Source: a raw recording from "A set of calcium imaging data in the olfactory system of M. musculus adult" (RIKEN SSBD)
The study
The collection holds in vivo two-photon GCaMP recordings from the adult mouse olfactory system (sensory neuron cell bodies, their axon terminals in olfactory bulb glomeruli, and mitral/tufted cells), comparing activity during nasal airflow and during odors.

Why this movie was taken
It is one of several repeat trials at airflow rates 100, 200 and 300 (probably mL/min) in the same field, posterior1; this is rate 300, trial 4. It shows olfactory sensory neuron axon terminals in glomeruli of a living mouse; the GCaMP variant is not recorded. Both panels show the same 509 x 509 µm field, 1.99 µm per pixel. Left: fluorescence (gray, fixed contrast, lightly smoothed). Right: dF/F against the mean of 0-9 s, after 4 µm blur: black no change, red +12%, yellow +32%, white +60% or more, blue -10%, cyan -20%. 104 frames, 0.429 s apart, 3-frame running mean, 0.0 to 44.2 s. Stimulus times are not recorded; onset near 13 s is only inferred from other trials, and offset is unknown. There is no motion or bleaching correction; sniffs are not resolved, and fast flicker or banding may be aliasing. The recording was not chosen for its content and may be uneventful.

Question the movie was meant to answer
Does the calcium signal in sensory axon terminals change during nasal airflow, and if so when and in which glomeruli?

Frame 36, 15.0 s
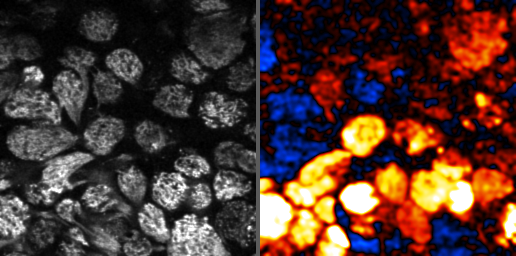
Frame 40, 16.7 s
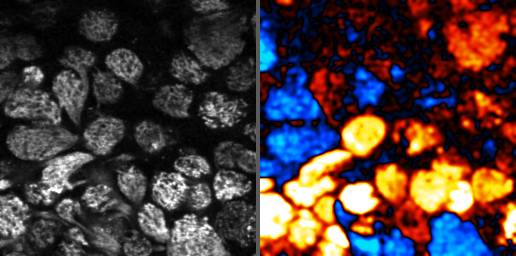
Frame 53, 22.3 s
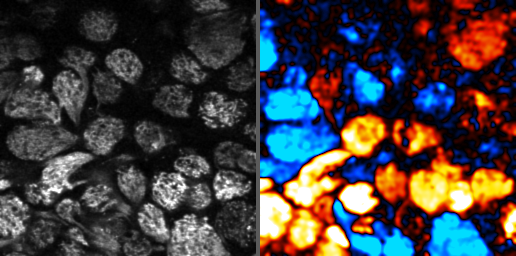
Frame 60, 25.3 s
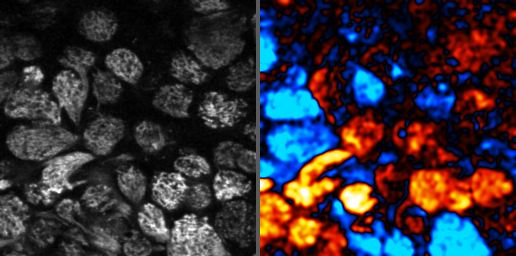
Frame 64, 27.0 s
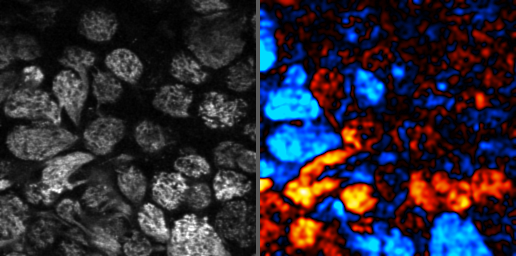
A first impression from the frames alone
Deep, delayed and long-lasting suppression may reflect loss of a tonic nasal drive. Seen: suppression becomes clear near 15 s, over a second after the first excitation, takes several seconds to reach about 20-30% below rest, lags the excitatory collapse near 24 s and is incomplete some 20 s later. Neighbouring excitation therefore does not set it moment by moment. Established: sensory neurons can fire tonically, and odor ligands can suppress some receptors. Inference: beyond the neural inhibition in the notes, airflow might wash away ambient or self-produced odor, or cool and dry the mucosa, lowering tonic firing; slow recovery would then be odor return or rewarming. Slow GCaMP decay alone could explain part of the gradual fall, not the long recovery.

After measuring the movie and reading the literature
Airflow dims some smell-nerve endings, with slow recovery
When air flows through a mouse's nose, a fixed minority of smell-nerve endings in one imaged field loses about a quarter of its resting calcium-sensor signal, and most of these areas recover over tens of seconds, slower than the sensor alone would explain; the cause was not tested.

First, what is untested: nothing here separates a change in the nose from inhibition in the bulb. That needs cell-body imaging, a calcium-insensitive channel, blockers or a breathing trace, and none exists for these files.

What is seen is that most responding glomeruli brighten during airflow while a fixed minority dims. In the main trial the meshwork, large oval, bright and upper-left edge glomeruli fall by 30, 27, 24 and 43% against baseline noise of 1-2.4%. Drift of at most 0.3 pixel cannot produce this, and neighbours brighten or stay flat. The pattern repeats in the four rate-300 trials (r at least 0.992) and in one rate-200 trial; at rate 100 it is weak. Suppression increases with rate in 7 of 7 automatic regions (9/10, 14/16 and 6/6 under other settings). All movies share one field.

The claimed delay does not survive. Treated as a step seen through a slow lag, suppression starts at a median of 13.9 s and excitation at 13.5-14.05 s; the two also end together within error. The three-frame mean and 0.43 s sampling limit any finer statement.

The slow recovery survives, narrowed. After subtracting non-responding glomeruli, 33 of 35 structure-trials need a slow tail beyond one lag; one further suppressed glomerulus needs none in 5 of 5. Against this, non-responders themselves fall late by about 5-8% in two trials, so up to half or more of the raw late deficit there is global. Stricter automatic counts find lasting deficits in all four trials in only 4 of 7, 5 of 10, 8 of 16 or 5 of 6 suppressed regions. Running averaging cannot create a tail of tens of seconds; saturated pixels (1-6%) affect only the depth in the bright glomerulus.

Reduced tonic sensory input is my favoured cause (about 50%), because dimming is multiplicative and includes fibre-like structures (identity inferred), and because basal glomerular activity depends on sensory spiking and nasal airflow. Bulbar inhibition (about 30%) fits the shared timing. My earlier argument that suppressed glomeruli lie far from excited ones depended on segmentation and is withdrawn. Odor washout is the less likely nasal version, since clean air did not significantly change the basal map in awake mice. Cooling, drying, mechanics and contaminants cannot be separated.

The nearest opened paper, PMC6768483, already reports mild dorsal-bulb suppression of sensory input by pressure changes. What remains possibly new is the slow recovery in a subset of glomeruli. The probable source, Iwata et al. 2017, was unavailable; its Fig. 1D likely uses these files (inference).

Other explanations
1. Presynaptic or longer-range bulbar inhibition, about 30%. For: onset and lift coincide with excitation, and it grows with it. Against: outlasts most excitation; fibre-like structures dim; PMC7335155 calls GABA-B suppression of OSN input largely intraglomerular. Not excluded.
2. Odor in the supplied air acting as inverse agonist, about 10%. Air purity unknown.
3. Ambient/self-odor washout, about 12% (counted above). Against: clean air at 300 mL/min did not significantly change the basal map in awake mice (PMC13116878), with a different reporter and state.
4. Changed breathing after the flow, about 5-10%. No breathing trace; some glomeruli stay raised late, so after-effects have both signs.
5. Slow GCaMP decay: fits the gradual fall, but a single-lag model is rejected for the recovery in 33 of 35 structure-trials, and one suppressed glomerulus recovers fast in 5 of 5.
6. Global drift/bleaching: contributes to the late deficit in 300_1 and 300_3, but the tail survives subtraction. Motion/focus as the main cause under 5%. Glomerulus-specific pH or blood-volume effects not excluded.

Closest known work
NEAREST: PMC6768483 (passages opened): OMP-GCaMP6f sensory input, carbon-filtered air and vacuum; the dorsal bulb 'only shows mild response suppression' with pressure changes. Same: airflow/pressure lowers OSN glomerular signal. Differs: z-scored averages; passages read show no lasting tail. Left as new: only the slow, glomerulus-specific recovery at higher flow.
PMC13116878 (passages opened): basal glomerular activity depends on OSN spiking and nasal airflow, little on ambient odor. Differs: awake, Twitch-2B ratios, plugging and clean air, no seconds-scale time course.
PMC7335155 (passages opened): OSN terminals and somata; inhibitory responses more easily detected in glomeruli. Differs: odors.
PMC12506969 (passages opened): airflow discrimination and bulb inhibition; no matching suppression in passages read.
PMC5676773 (abstract only): odor inhibition of constitutively active fly receptors.
Inagaki et al. 2020 (cited) and Wu et al. 2017 not available.

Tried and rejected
Onset delay over 1 s: not supported after modelling. Distance argument against local inhibition: dropped, since it depended on segmentation. My first tail fits lacked subtraction of non-responders; repeated with it. Motion/focus as main cause rejected. Per-trial single-exponential fits unstable. Fitted tail time constants vary (about 5-60 s) and are not trusted. Source paper and Wu 2017 not open; last search refused by quota. Sensitivity: the same traces detect excitation and hold non-responders within about 9%.

